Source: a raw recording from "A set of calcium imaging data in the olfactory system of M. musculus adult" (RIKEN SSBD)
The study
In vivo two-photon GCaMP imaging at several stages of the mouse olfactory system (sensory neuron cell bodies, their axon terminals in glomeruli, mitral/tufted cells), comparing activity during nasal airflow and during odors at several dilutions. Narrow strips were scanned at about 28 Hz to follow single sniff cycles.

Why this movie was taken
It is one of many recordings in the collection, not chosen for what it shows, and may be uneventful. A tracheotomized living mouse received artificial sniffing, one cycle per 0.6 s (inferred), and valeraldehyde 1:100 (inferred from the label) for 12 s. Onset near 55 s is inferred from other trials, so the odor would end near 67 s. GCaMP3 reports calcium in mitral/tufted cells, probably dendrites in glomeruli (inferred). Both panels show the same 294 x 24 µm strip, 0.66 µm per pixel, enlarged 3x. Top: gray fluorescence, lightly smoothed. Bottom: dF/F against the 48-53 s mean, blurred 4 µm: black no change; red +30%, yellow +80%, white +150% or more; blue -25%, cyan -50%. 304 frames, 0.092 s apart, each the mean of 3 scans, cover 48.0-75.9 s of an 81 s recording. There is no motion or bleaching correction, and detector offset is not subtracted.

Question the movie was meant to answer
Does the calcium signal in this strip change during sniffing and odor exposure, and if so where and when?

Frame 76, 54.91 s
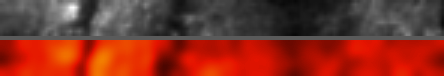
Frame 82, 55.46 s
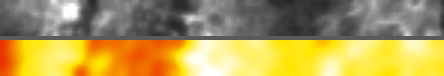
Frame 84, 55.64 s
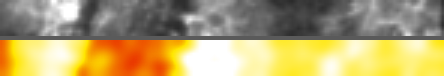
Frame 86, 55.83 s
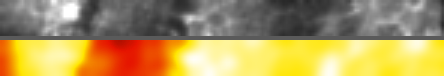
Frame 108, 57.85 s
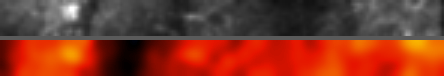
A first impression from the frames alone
One small domain fires first, goes silent during odor, then becomes airflow-responsive. The core reaches about 40% in the first odor frame, peaks near 68% and slips while its neighbours still climb. It sits near or just below its mean from about 58 to 72 s. From about 73 s it gains sniff-timed bursts of up to 28%, although its airflow swing before odor was only about 1%. The late bursts fill much the same domain that had been silent (74.24 and 75.07 s), as expected of one glomerular unit changing state. The notes report silencing in the repeats, with late recovery in two and none by 76 s in a third. Simple receptor adaptation explains the silence but not an airflow response larger than before odor. Release from presynaptic or interneuron inhibition, or post-odor potentiation of airflow input, are guesses.

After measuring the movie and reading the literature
Glomerulus silenced by strong odor, then returns late
In one patch of a mouse's smell-processing brain region, a small domain responded briefly to a strong odor in 4 of 4 trials and then went nearly silent, and in 3 of 4 it restarted in time with the sniffs 3-6 seconds after the odor was thought to end; why it restarts was not tested.

What needs saying first: the cause is untested. The files contain no odor sensor, lower dose, sensory-terminal or odor-free recording, and everything concerns one domain in one animal.

What is seen: a domain about 25-35 um wide responds to the onset of valeraldehyde, stops climbing within a few frames and collapses within about two seconds, in 4 of 4 recordings, while its neighbors follow every sniff. In 3 of 4 it comes back after odor with sniff-timed bursts, from 72.1, 71.8 and 70.0 s in recordings 2-4; recording 1 has none by 75.9 s. The bursts fill the silenced pixels (overlap 0.70-0.85), keep fine structure and position and are present in raw gray levels.

Could processing create it? Averaging three scans and 4 um blurring cannot create a 3-6 s delay, and dividing by baseline does not, because raw levels rise by 12-31 units. The excerpt does hide whether the activity persists to 81 s. Blur may add some signal from the left domain in recording 2. Drift between recordings is real and weakens every cross-trial trend.

Two parts of the first reading narrow. 'Fires first' fails as a robust claim: the core's rise is largest in only 2 of 4. 'Becomes airflow-responsive' is one option among several. Favoring odor-driven bursts: a tonic rise, and timing 30-50 deg (50-80 ms) earlier relative to other domains than the domain's own pre-odor rhythm in both testable recordings, though windows separate fully in only 4 of 6 comparisons. Favoring lasting airflow gain: pre-odor sniff swing grows over recordings in core, left and right but not middle. Against residual odor: the middle domain is not active late.

I put overdrive followed by recovery onto trace odor at about 50%, release from inhibition or rebound at 22%, lasting airflow gain at 17%, change of state 7%, artefact 4%.

The return grows over recordings (raw 0.7, 12.3, 24.8, 31.2). I drop the claimed opposite trend in the right domain, which comes mainly from a rising baseline.

Nearest opened paper: PMC11908152, where sensitive mouse mitral/tufted glomeruli respond less to stronger odor. Left as new in what I could read is the delayed sniff-timed return. The probable source, Iwata et al. 2017 (inferred), could not be read and may plot these traces. Decisive tests: an odor sensor, a dilution series, terminal imaging, and the 76-81 s tail.

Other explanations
1. Lasting gain of airflow input after odor, about 17% (raised after). For: pre-odor sniff swing grows across recordings in three domains but not the middle one; late bursts are 3-8 times baseline. Against: burst timing differs from the core's own airflow timing in 2 of 2 testable recordings; absent after recording 1's odor; growth in swing could be between-trial drift.
2. Release from inhibition, or rebound, on ordinary input, about 22%. For: -6 to -7% undershoot in recordings 3 and 4. Against: the undershoot is at the same raw level as recordings 1 and 2, so it largely reflects a raised baseline. No terminal imaging; not excluded and may combine with the best guess.
3. Spontaneous or anesthetic change of state, about 7%. Against: in the same domain and after odor in 3 of 4. No odor-free recording to test it.
4. Focus, motion or display artefact, about 4%. Against: checks.

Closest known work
Nearest that I opened: PMC11908152 (passages). Mouse mitral/tufted glomeruli; nearly half respond less at higher concentration, more so in sensitive ones. Same: sensitive glomeruli giving less output to strong odor. Differs: described as a smaller response, not a fast collapse; no delayed sniff-timed return in the passages. What is left as new is that return, after a silence lasting past odor offset, in one domain.
PMC8474650 (passages): mitral/tufted adaptation; states that recovery time still needs to be determined. No late return in the passages.
PMC9925048 (passages): locust receptor neurons whose offset responses grow about threefold over pulses. Same: growth with repetition. Differs: insect, 0.5-1.75 s intervals, no silence-and-return in one cell described.
PMC3578271 (passages): mouse juxtaglomerular OFF cells. Differs: cell type, no long delay or sniff timing.
PMC6397952 (passages): mitral/tufted cells signaling concentration decrements between sniffs. Differs: timescale.
PMC5960692 (passages): post-odor responses in fly. Differs: organism, no sniffing.
PMC7378796 (passages): sniff locking in mouse bulb.
PMC7335155 (passages): used only for the Iwata citation.
PMC6666444 (Lecoq 2009, peripheral adaptation at high concentration): likely closer, not readable.

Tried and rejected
- Right-domain opposite trend: rejected as mainly a baseline effect.
- Falling odor supply as the cause of the trend: not supported, since raw odor-period levels are flat in left (90.1, 87.9, 90.2, 88.5) and nearly so in middle (42.3, 38.3, 38.2, 37.9), though these may be saturated.
- 'Fires first': not robust.
- Focus/motion within the bursts: rejected. Drift between recordings: NOT excluded for cross-trial trends.
- Dim gap: also rises late (raw +1.4, 2.4, 4.2, 7.2) and swings (up to 2.4), consistent with blur or light spread from bright neighbors; the core's swing (7-16) exceeds the left's late swing in recordings 3 and 4 but not 2 (7.0 vs 8.3), so a small left contribution to the core in recording 2 is possible.
- Absolute sniff clock over the movie: unusable.

